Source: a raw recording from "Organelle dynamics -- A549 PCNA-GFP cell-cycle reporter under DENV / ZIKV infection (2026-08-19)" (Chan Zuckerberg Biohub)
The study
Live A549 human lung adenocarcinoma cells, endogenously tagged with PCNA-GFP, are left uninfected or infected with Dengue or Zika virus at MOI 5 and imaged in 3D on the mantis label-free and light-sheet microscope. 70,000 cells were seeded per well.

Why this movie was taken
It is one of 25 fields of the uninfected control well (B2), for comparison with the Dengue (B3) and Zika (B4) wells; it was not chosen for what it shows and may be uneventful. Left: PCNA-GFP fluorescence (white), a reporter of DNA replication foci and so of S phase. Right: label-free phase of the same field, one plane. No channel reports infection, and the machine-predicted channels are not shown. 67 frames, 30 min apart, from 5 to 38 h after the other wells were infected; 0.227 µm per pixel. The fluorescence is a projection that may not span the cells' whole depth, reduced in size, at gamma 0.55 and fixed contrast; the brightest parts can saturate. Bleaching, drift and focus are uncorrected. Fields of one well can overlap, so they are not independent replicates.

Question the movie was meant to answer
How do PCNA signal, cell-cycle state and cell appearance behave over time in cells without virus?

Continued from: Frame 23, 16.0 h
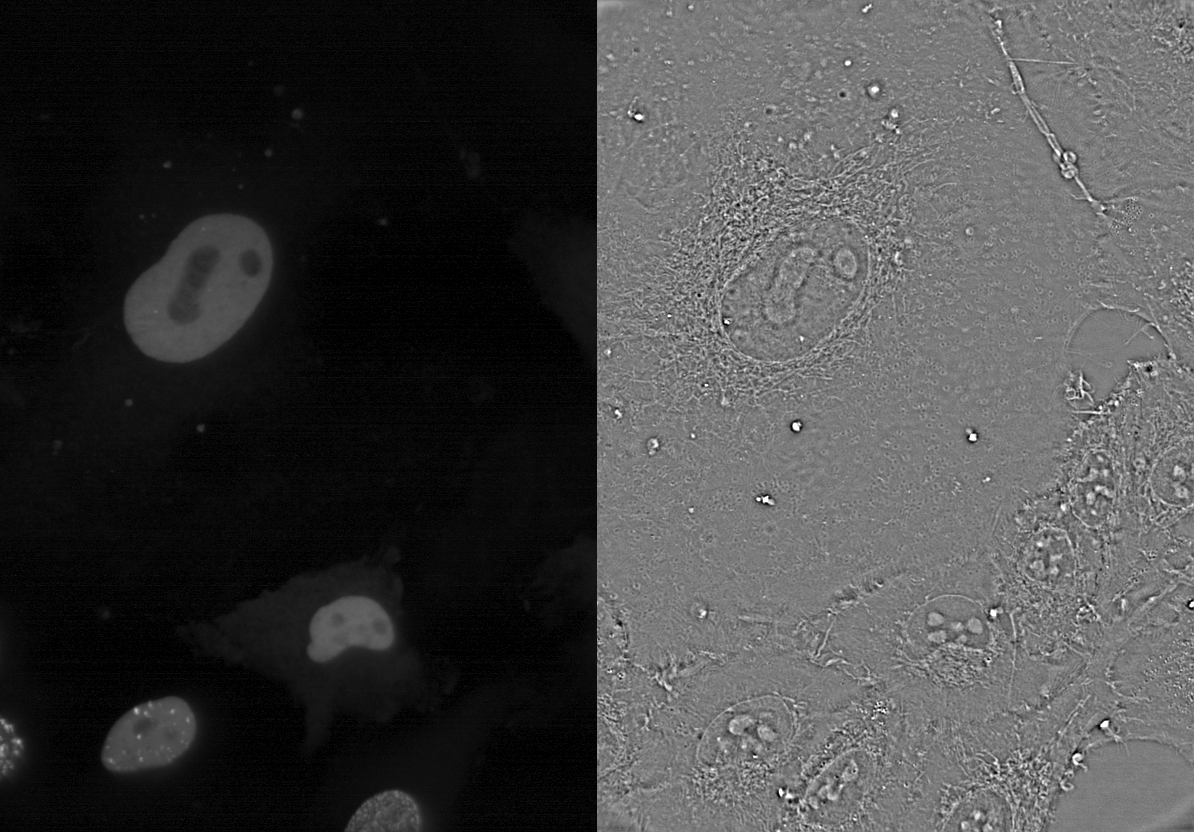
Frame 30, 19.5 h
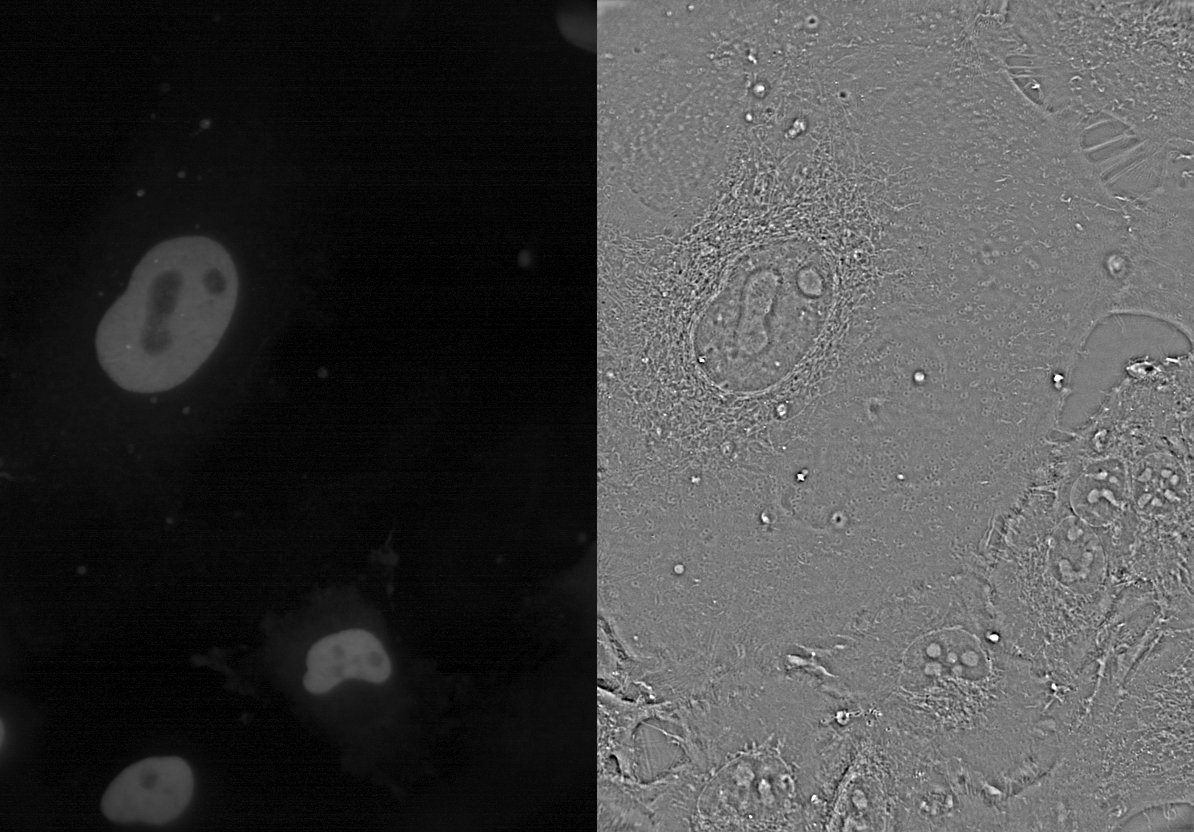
Two neighbouring cells complete DNA replication and pass into G2. The S-phase nucleus beside the larger daughter keeps only a few small PCNA foci at 16.5 h; the last two or three linger until 17.5 h, and it is smooth from 18.0 through 19.5 h. The nucleus at the nearby field edge is smooth by 17.0 h. The persistence of the smooth state shows that the end of replication was real. In the first cell it came in two steps: most PCNA left the DNA within about half an hour, while a few sites, probably the last to replicate or to be cleared of clamps, took up to two hours more. The finer-focused nucleus leaves the field by 17.5 h, so its finish is unseen.

The larger daughter still has no foci 12.5–13 h after anaphase, so G1 is long, or it has paused. It withdraws its long arm between 17.0 and 18.0 h, leaving a ragged remnant, while its cytoplasm spreads on the opposite side.

At 18.0 h, a PCNA-poor cell at the far edge is contracted and dense; nucleated, spread cells occupy that spot by 19.0 h. Mitosis is likely, but no plate or paired daughters are clear. The giant nucleus turns but keeps the same few faint puncta it has carried since about 9 h, too sparse to be replication.

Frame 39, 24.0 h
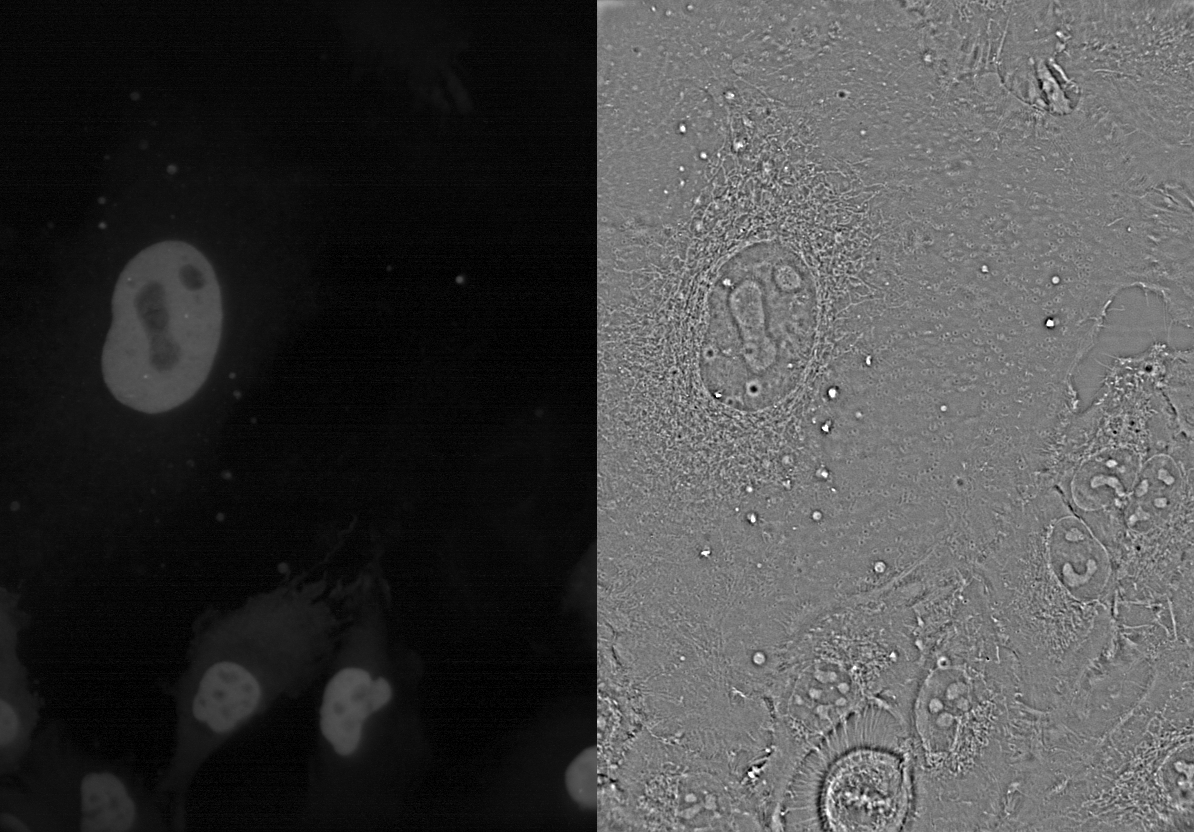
The cell followed through S phase beside the larger daughter now completes G2 and divides, confirming that its smooth PCNA marked G2. Its nucleus is still intact at 21.5 h. By 22.0 h the cell is round, tethered by retraction fibres, and PCNA fills it except for a thin dark band, so the envelope has broken down and a metaphase plate has formed. Two bodies lie side by side at 22.5 h, and by 23.0 h PCNA is concentrating in daughter nuclei. G2 therefore lasted roughly 4 h from the loss of the last foci, or about 6 h from the main release of PCNA, and this mitosis, at most about an hour to anaphase, lacked the earlier one's long delay. One daughter spreads toward the older, larger daughter by 24.0 h, several nucleoli already visible.

The neighbour that also finished S phase divided earlier, at the field edge: its PCNA is cell-wide by 20.0 h, and at 21.0 h the cell blebs around a re-formed nucleus. Its G2 was only about 3 h, so G2 length varies between neighbours.

A PCNA-poor cell below is rounded at 24.0 h with a rough central band in phase, probably a metaphase plate.

The larger daughter still lacks foci about 17 h after anaphase; its nucleus turns and grows a lobe. The prolonged G1 could reflect a quiescence-like pause. The giant nucleus remains smooth apart from its few puncta.

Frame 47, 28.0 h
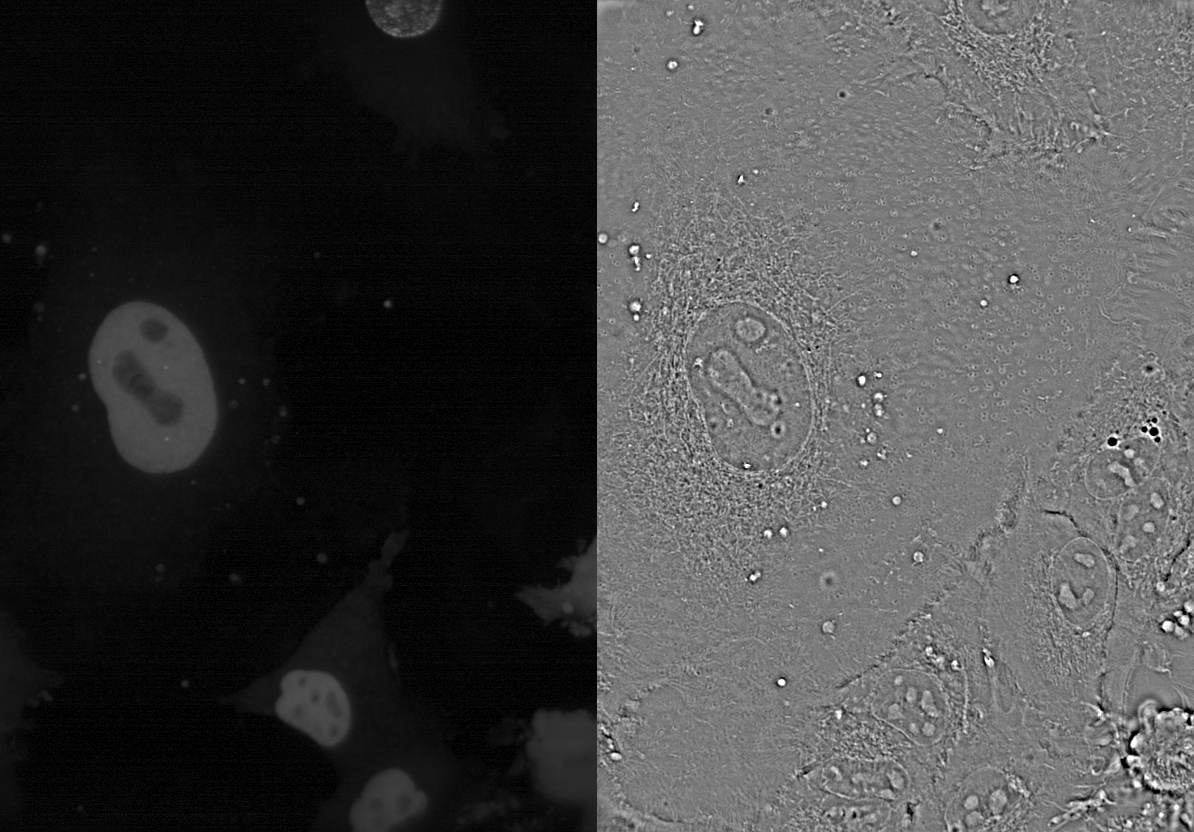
Two PCNA-positive cells at the field edge near the PCNA-poor group probably enter mitosis close together. One shrinks out of the field by 27.0 h, leaving retraction fibres. Its neighbour still has an intact, smooth nucleus then; by 27.5 h PCNA fills a retracting cell, implying envelope breakdown. At 28.0 h a ragged, PCNA-rich body reappears where the first cell had been, and the second body is blebbing. Post-division blebbing fits both, and they need not be sisters, but without a visible plate or re-formed nuclei, apoptosis is not excluded.

The PCNA-poor cell with the plate-like band divides: two adjoining bodies lie there at 24.5 h, one blebbing, and by 27.0 h two spread cells each hold a nucleus with nucleoli.

The newer daughter polarises: ragged ruffles become one tapering arm, a straight PCNA-containing tail disappears after 26.5 h, and its nucleus indents. It lacks foci about 5.5 h after division, as does the older daughter after about 21 h, strengthening the case for a pause in the older one.

A nucleus with foci, many along its rim, enters view, probably in mid S. The giant nucleus keeps rotating, its puncta turning with it, so they belong to the nucleus; the absence of any spreading focal pattern favours stable arrest.

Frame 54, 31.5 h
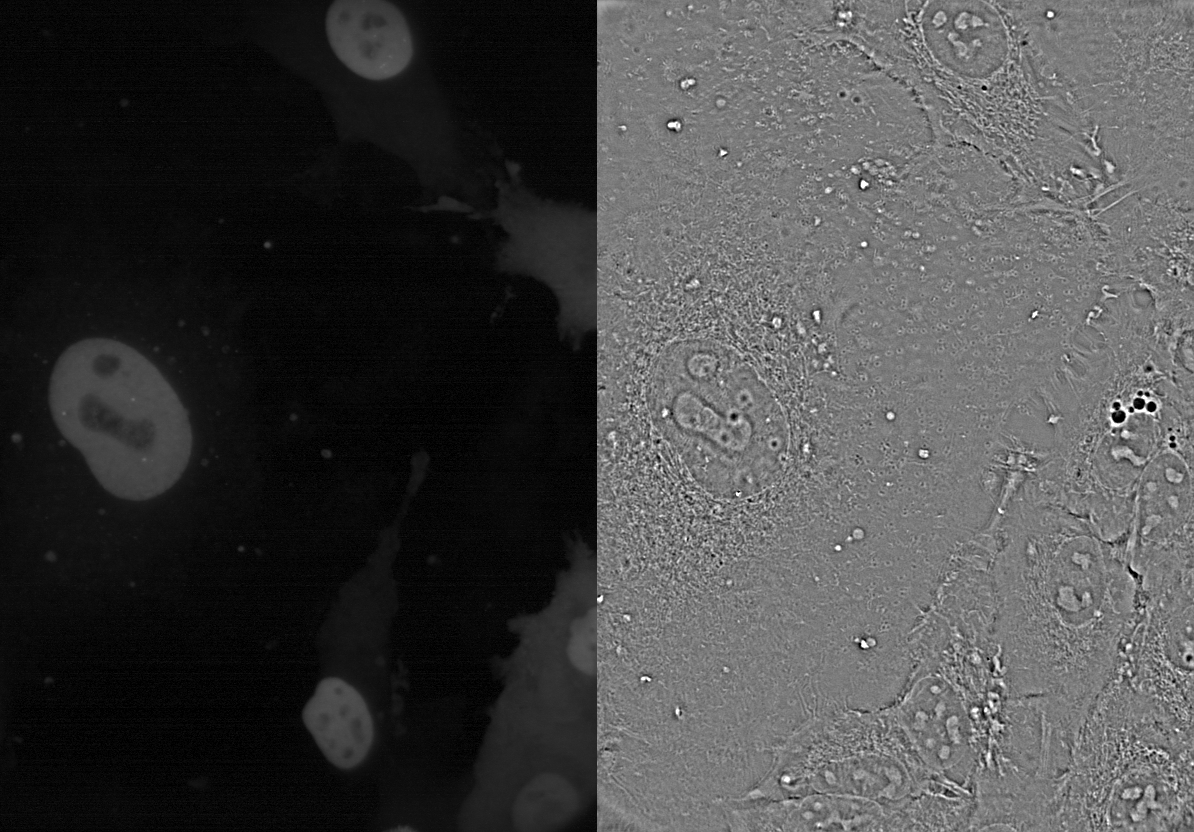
The older, larger daughter enters S phase at last, about 22 h after anaphase. Its nucleus, lying below the arm-bearing daughter, is smooth at 28.5 h and shows faint small foci at 29.0 h; by 29.5 h PCNA is in bright foci with dark gaps between, and they persist while it slides out of view. Its long G1 was therefore a pause and not a lasting arrest.

The replicating nucleus at the top edge finishes S phase. Its PCNA foci coarsen by 30.0–30.5 h into distinct bright clusters, as expected when late heterochromatin replicates. Most PCNA is released by 31.0 h, and at 31.5 h only a few small foci remain in smooth nucleoplasm, repeating the quick transition seen earlier.

The blebbing edge bodies spread, and PCNA concentrates in one nucleus by 29.0 h and more faintly in a second by 30.0 h. Re-formed nuclei support mitosis and make apoptosis, left open last time, unlikely. A notch in their margin and a faint edge between them at 31.0 h suggest two overlapping cells. Another PCNA-rich cell shows retraction fibres at 30.0 h and blebs at 30.5 h, then spreads to meet the G2 cell's tip, so it has probably divided too.

In one PCNA-poor cell, round vesicles that were tiny at 24 h enlarge beside an intact nucleus; vacuoles and lipid droplets are both possible. The arm-bearing daughter still lacks foci, and the giant nucleus keeps only its puncta.

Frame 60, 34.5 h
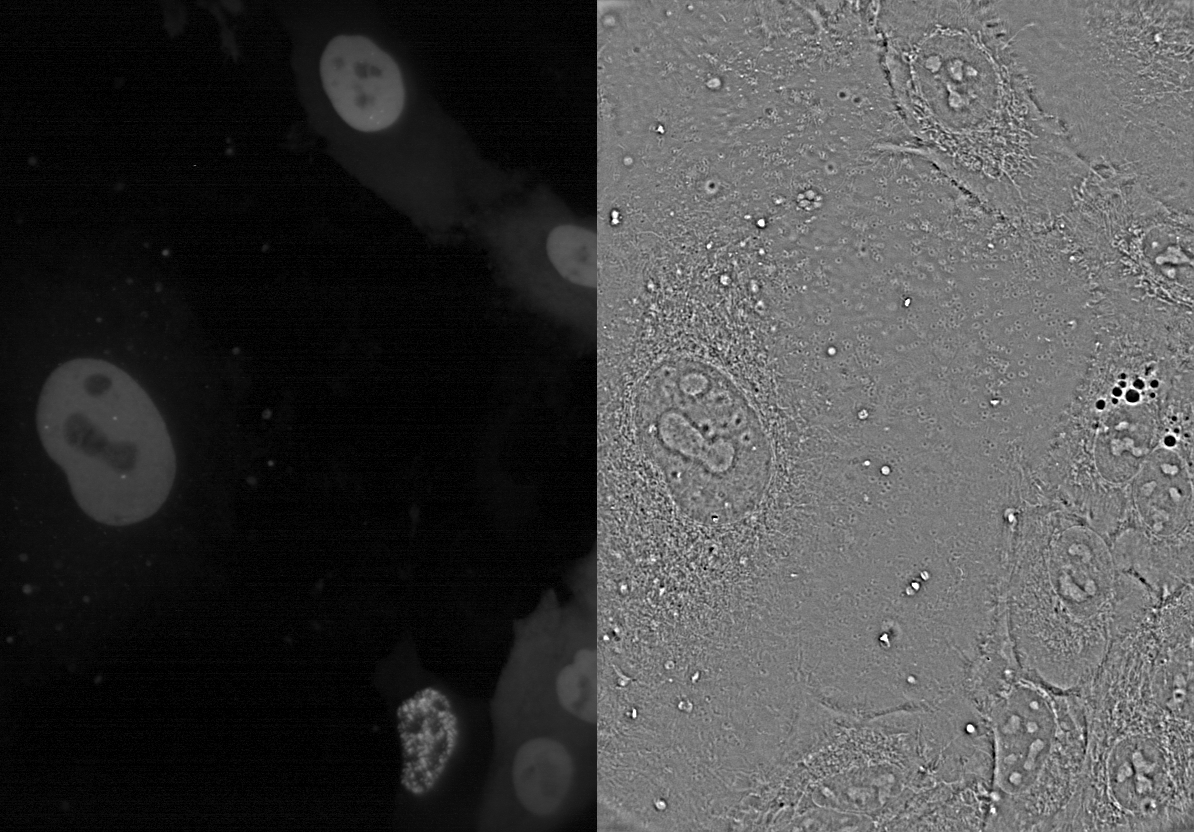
The arm-bearing daughter enters S phase, the second G1-to-S transition seen here. Its PCNA is smooth around dark nucleoli through 33.5 h; by 34.0 h bright foci fill the nucleus and the nucleoplasm between them is dark, and this persists at 34.5 h. PCNA has thus moved from the free pool onto DNA within about half an hour, as expected when many origins fire and clamps are loaded. This daughter can be followed continuously from the division near 22.5 h, so its G1 lasted about 11–12 h, roughly half that of the older daughter. The foci look coarse for early S, so replication stress or damage-related loading is not excluded, although the older daughter's foci were also bright and dense at onset.

The arm thins and withdraws before the foci appear, leaving a small remnant, while the nucleus narrows and shifts toward the edge cells. There, phase shows a dark margin beside one of the two smooth nuclei, so they more likely lie in two overlapping cells than in one binucleate cell. The top cell stays in interphase, its last small foci fading by about 33.5 h. Vesicles keep collecting in the PCNA-poor cell and appear in its neighbour, yet both nuclei look intact. The giant nucleus shows only sparse puncta.

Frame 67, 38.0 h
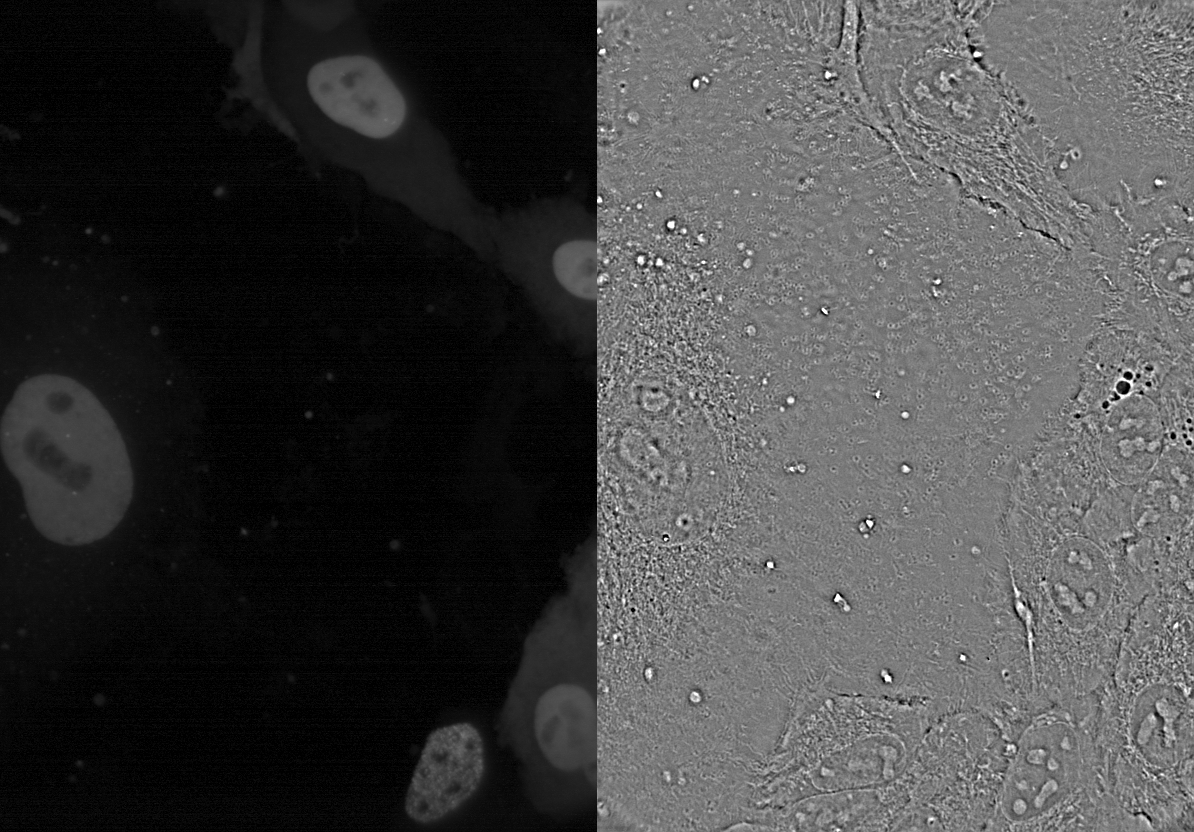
The arm-bearing daughter is well into S phase, and its PCNA has stayed bound to foci for about four hours. The coarse, bright foci of 34.5 h give way to finer, more numerous ones by 38.0 h, while the nucleus broadens and nucleoli form clear gaps. This persistence makes damage-related loading less likely than I suggested. The fine pattern fits early to mid S, when many small euchromatic domains replicate; nuclear flattening may help resolve them.

The top cell remains in interphase about 7 h after most of its PCNA was released. Measured the same way, the first cell's G2 was about 6 h, so this one is already a little longer. Slow mitotic entry or a pause would explain this. The two smooth nuclei at the edge overlap from 36.0 h before one leaves view, as expected if two cells lie partly over each other, though binucleation cannot be strictly excluded.

The giant nucleus ends the movie without replicating or dividing in 33 h. Its few puncta keep their places beside the nucleolus, suggesting stable nuclear structures, not moving replication sites, and favouring lasting arrest.

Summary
PCNA-GFP follows each cell's replication machinery: free and smooth in G1 and G2, bound at foci in S phase, and mixed with the cytoplasm when the envelope opens in mitosis. The cells cycled out of step. One cell, mitotic from 5.0 h, entered anaphase between 6.5 and 7.0 h; its daughters rebuilt nuclei by 7.5 h and respread at very different rates. The larger one stayed smooth for about 22 h, then gained S-phase foci at 29.0–29.5 h. A neighbour already replicating at 5.0 h coarsened its foci, released most PCNA by 16.0 h and lost the last foci by 18.0 h. It stayed smooth through G2, opened its envelope between 21.5 and 22.0 h, and divided by 22.5 h. One of its daughters gained foci at 34.0 h and was still replicating at the end. Another nucleus finished S phase by about 31 h but had not divided by 38.0 h. The giant cell neither replicated nor divided. Several PCNA-poor cells appeared to divide, two of them clearly.

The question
The movie answers partly. Without virus, PCNA passes through smooth, focal, smooth and cell-wide states in the expected order, best shown by one cell and its daughter from 5.0 to 38.0 h. That cell had dense foci for at least 10.5 h, then a G2 of roughly 4 h from its last foci (about 6 h from the main release); a neighbour's G2 was only about 3 h. S-phase onset was caught twice, after G1 phases of about 22 h and 11–12 h. In phase, cells lose nucleoli and round in mitosis, then bleb, spread and re-form nucleoli, and two interphase cells accumulate large vesicles. Blebbing, retraction, rounding and vesicles therefore do not by themselves indicate infection. Clear cell death was not seen. Few labelled cells, exits from view and 30-min sampling prevent population timings, and this movie alone cannot show a viral effect.

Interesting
1. A mitosis lasting at least 1.5 h produced a daughter with a G1 of about 22 h; a mitosis of at most about 1 h produced one with a G1 of 11–12 h. In other cells, mitoses beyond a threshold (90 min in one study) give p53-dependent G1 arrest, through 53BP1 and USP28 (PMC10702821), and A549 cells have wild-type p53 (PMC6487694). Here the daughter was delayed but did replicate, so a lasting arrest is ruled out for it. DNA damage inherited from the mother's S phase, acting through p21 (PMC5364389), or a spontaneous G0 pause would also fit. The comparison rests on one cell each; lineage tracking with a p21 reporter and USP28 loss would test it.

2. The giant cell showed no S-phase pattern for 33 h yet kept an organised, rotating nucleus with the same few puncta. Polyploid, senescence-like arrest is plausible; confidence is high for the absence of S phase, low for ploidy. Size alone does not explain it, since a very large nucleus in another field of this well did show S-phase foci. DNA content, EdU, p21 and senescence-associated β-galactosidase would test it.

3. PCNA-poor cells divide, so low signal does not mean quiescence. Weak or absent tagging is likely, and would bias PCNA-based counts. Total-PCNA staining beside GFP, plus genotyping of sorted dim cells, would separate silencing from missing tags.

